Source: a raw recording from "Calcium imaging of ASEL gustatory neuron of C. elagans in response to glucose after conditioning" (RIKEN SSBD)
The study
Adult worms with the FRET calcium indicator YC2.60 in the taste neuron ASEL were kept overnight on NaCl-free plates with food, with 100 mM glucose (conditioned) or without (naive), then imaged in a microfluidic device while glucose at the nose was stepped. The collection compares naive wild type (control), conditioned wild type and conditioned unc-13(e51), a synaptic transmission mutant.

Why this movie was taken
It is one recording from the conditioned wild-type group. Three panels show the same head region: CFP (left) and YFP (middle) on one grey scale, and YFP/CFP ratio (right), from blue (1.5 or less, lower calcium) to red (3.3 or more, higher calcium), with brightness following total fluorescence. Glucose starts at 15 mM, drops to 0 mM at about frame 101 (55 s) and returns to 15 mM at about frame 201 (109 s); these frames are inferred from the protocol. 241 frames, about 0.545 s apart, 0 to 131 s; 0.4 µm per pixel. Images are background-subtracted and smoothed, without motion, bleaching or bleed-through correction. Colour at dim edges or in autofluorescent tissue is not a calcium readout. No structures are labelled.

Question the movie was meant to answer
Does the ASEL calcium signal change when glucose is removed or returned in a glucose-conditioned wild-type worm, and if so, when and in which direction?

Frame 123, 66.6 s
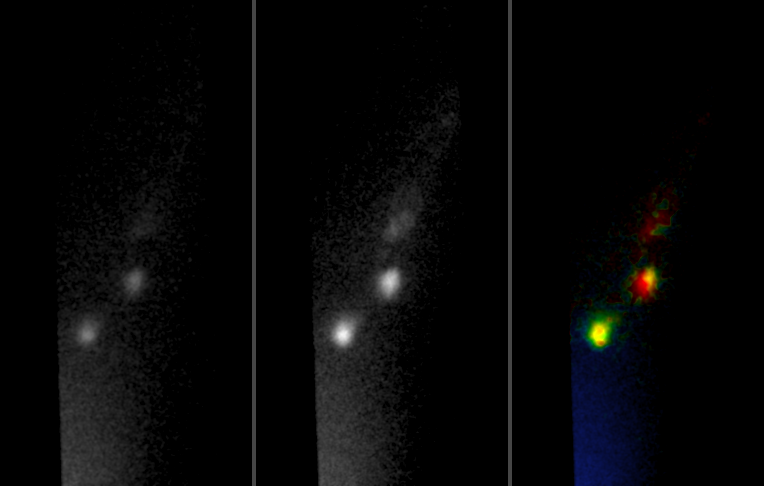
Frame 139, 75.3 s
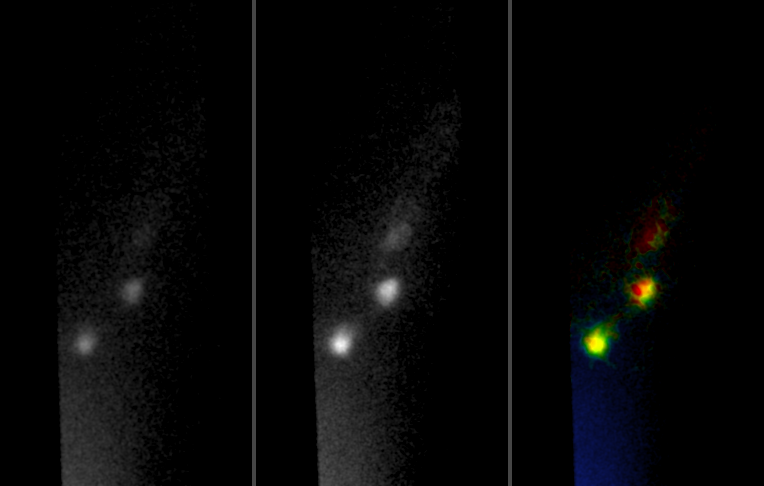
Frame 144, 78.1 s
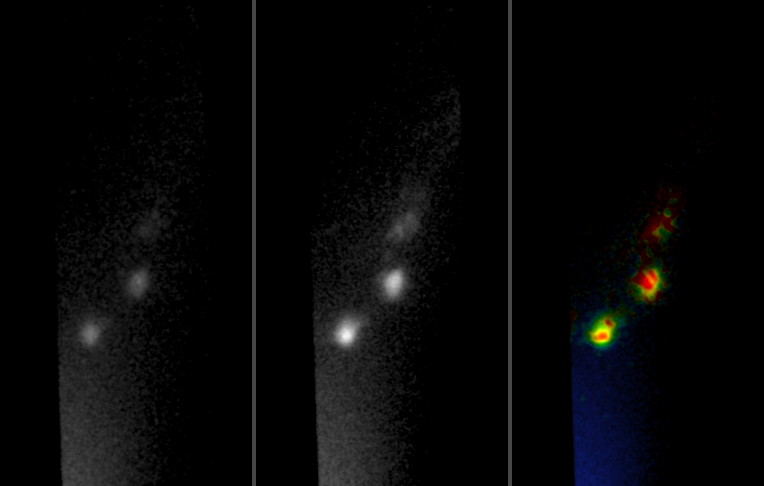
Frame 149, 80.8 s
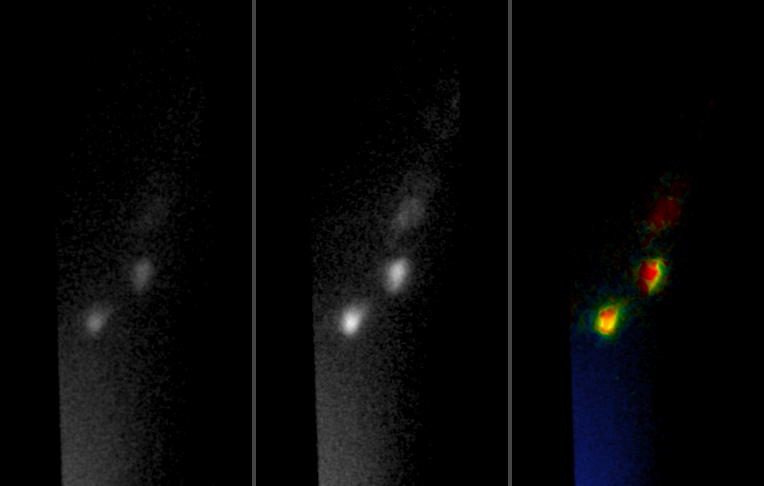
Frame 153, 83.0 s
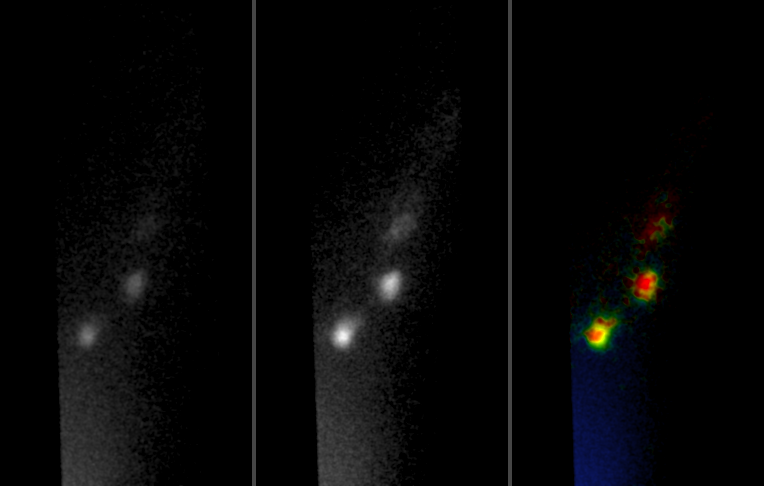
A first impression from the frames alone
Glucose removal switches calcium to a tonic, barely adapting high state that ends when glucose returns. Seen: both ratios step up at 54.6-55.1 s (about 2.2 to 3.1 in the rear body, 2.5 to 3.5 ahead), stay near 3.0 and 3.3 for about 50 s, then fall from 109.7 s. CFP and YFP move in opposite directions at both edges. Known: ASEL is an ON cell for NaCl, so a rise on removal is the opposite sign. Inference: if one body is ASEL, the cell behaves like a two-state reporter of glucose absence and not like a brief change detector. That would require lasting depolarisation, or glucose holding down a standing drive. Identity, a single worm and inferred step times limit this.

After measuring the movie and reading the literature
Taste neuron stays active while glucose is absent
In this worm, calcium in the labelled taste neuron jumps when glucose is removed, stays high for about 50 seconds and falls when glucose returns, as the source paper reports on average; the flat, switch-like shape was seen in this worm only (1 of 6 measured).

In this conditioned worm, glucose removal switches on the labelled taste neuron and it stays on. The rear body's YFP/CFP ratio goes from 2.23 to 2.97, holds there for about 50 s and falls to 1.75 after return; the front body goes from 2.39 to 3.36, sags to 3.19, and falls to 1.89. The largest rise of the whole record is at frame 103 and the largest falls are at 204-206. The channels move oppositely, ratio barely follows movement, gut fluorescence has no matching step, and ROI size does not matter. The observation holds. The display is smoothed and 8-bit, which cannot create opposite changes in two channels timed to both switches.

What it means is largely printed already. The source paper says that ASEL calcium stays high while glucose is low and drops on return, more so on average after conditioning, and notes the opposite sign to sodium.

The stronger claim, a two-state and barely adapting reporter of glucose absence, fits 1 of 6 worms measured. A clear rise at removal appears in 4 of 6. Of the rest, naive8's rise is no larger than its spontaneous peaks, and cond12 was already rising, with its largest step at frame 123. The largest fall coincides with glucose return only in this worm. Conditioned worm 10 drops below its starting level twice in 0 mM, with CFP up 27-28%, YFP down 8-11%, and no change in focus, and it rises again at the end with glucose present. Worm cond12 and the unc-13 worm fall about 13 s and 5 s before the inferred return, naive12 decays to about 31% of its rise. Switch times are inferred, so an early return in those two cannot be excluded.

Two causes of the flatness remain untested. Slow fluctuations shrink on the plateau, as a high-affinity indicator near its ceiling would give, but there is no calibration. ASEL also makes all-or-none, stimulus-long depolarisations to NaCl, but calcium from one worm cannot show bistability, and mixture fits were mixed. Osmolarity was matched with glycerol, yet no mock switch was found. The two bodies are probably soma and neurite of one ASEL; this is inferred from their rigid joint movement.

What may be left as new is small: single-worm variability, above all reciprocal drop-outs while glucose is absent (1 of 6). Whether conditioning lengthens the high periods was not tested, and naive12's mean rise equals that of a conditioned worm, which speaks against it.

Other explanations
1. Indicator compression flattens the top. YC2.60 has high affinity (established knowledge). For: slow fluctuations shrink 1.6 to 2.4-fold in cond8 and rear-front correlation falls from 0.83 to 0.32. Against: five other worms still vary during 0 mM, some at higher ratios. Not testable without calibration. As contributor to the flatness about 40%; as the whole response under 3%.
2. Regenerative two-state depolarisation. For: all-or-none, stimulus-long ASEL depolarisation to NaCl is published; cond10's dips are fast. Against: gradual decline in naive12 and unc13_10. About 20%.
3. Osmotic, glycerol or flow response. Buffers were adjusted to 350 mOsm with glycerol, so glycerol is exchanged for glucose; no mock switch was found. About 5%.
4. Motion, focus, bleaching, display or processing artefact. Reciprocal channels, total constant, gut flat at ON, ROI-size independent. Under 2%.
5. Not ASEL. For one of the two bodies about 15%; both under 3%.
6. Coincident spontaneous activity. Under 2% in this movie. In naive8 it cannot be excluded: its largest rise is at frame 177, unrelated to a switch.

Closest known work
PMC10503759, opened (nearest): same experiment, same sustained OFF response, same opposite sign to Na+. Left over: single-worm shape (1 of 6 flat) and reciprocal dips in 0 mM (cond10), which the passages read do not describe.
PMC6401061, opened: all-or-none ASEL depolarisation lasting through NaCl application; differs in stimulus (NaCl increase) and in measuring voltage.
PMC6333676, abstract only: ASEL/ASER responses to NaCl changes.
PMC6705685 (Wang 2017), not opened: cited by the source for ASEL activation by Na+ increase.

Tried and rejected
My first draft said the step is at the switch in 6 of 6 movies; a whole-record test corrected this to 4 of 6 clear. First tracking lost the cell in cond12 (redone). One test script returned nothing and was rerun. Exponential off fits failed for naive8 and were too uncertain for cond12. Mixture fits gave mixed results. cond10's ratio rises again in its last frames with glucose present, reciprocally, which a strict glucose reporter would not do. Searches for YC2.60 saturation or sustained/bistable sensory calcium found nothing closer.

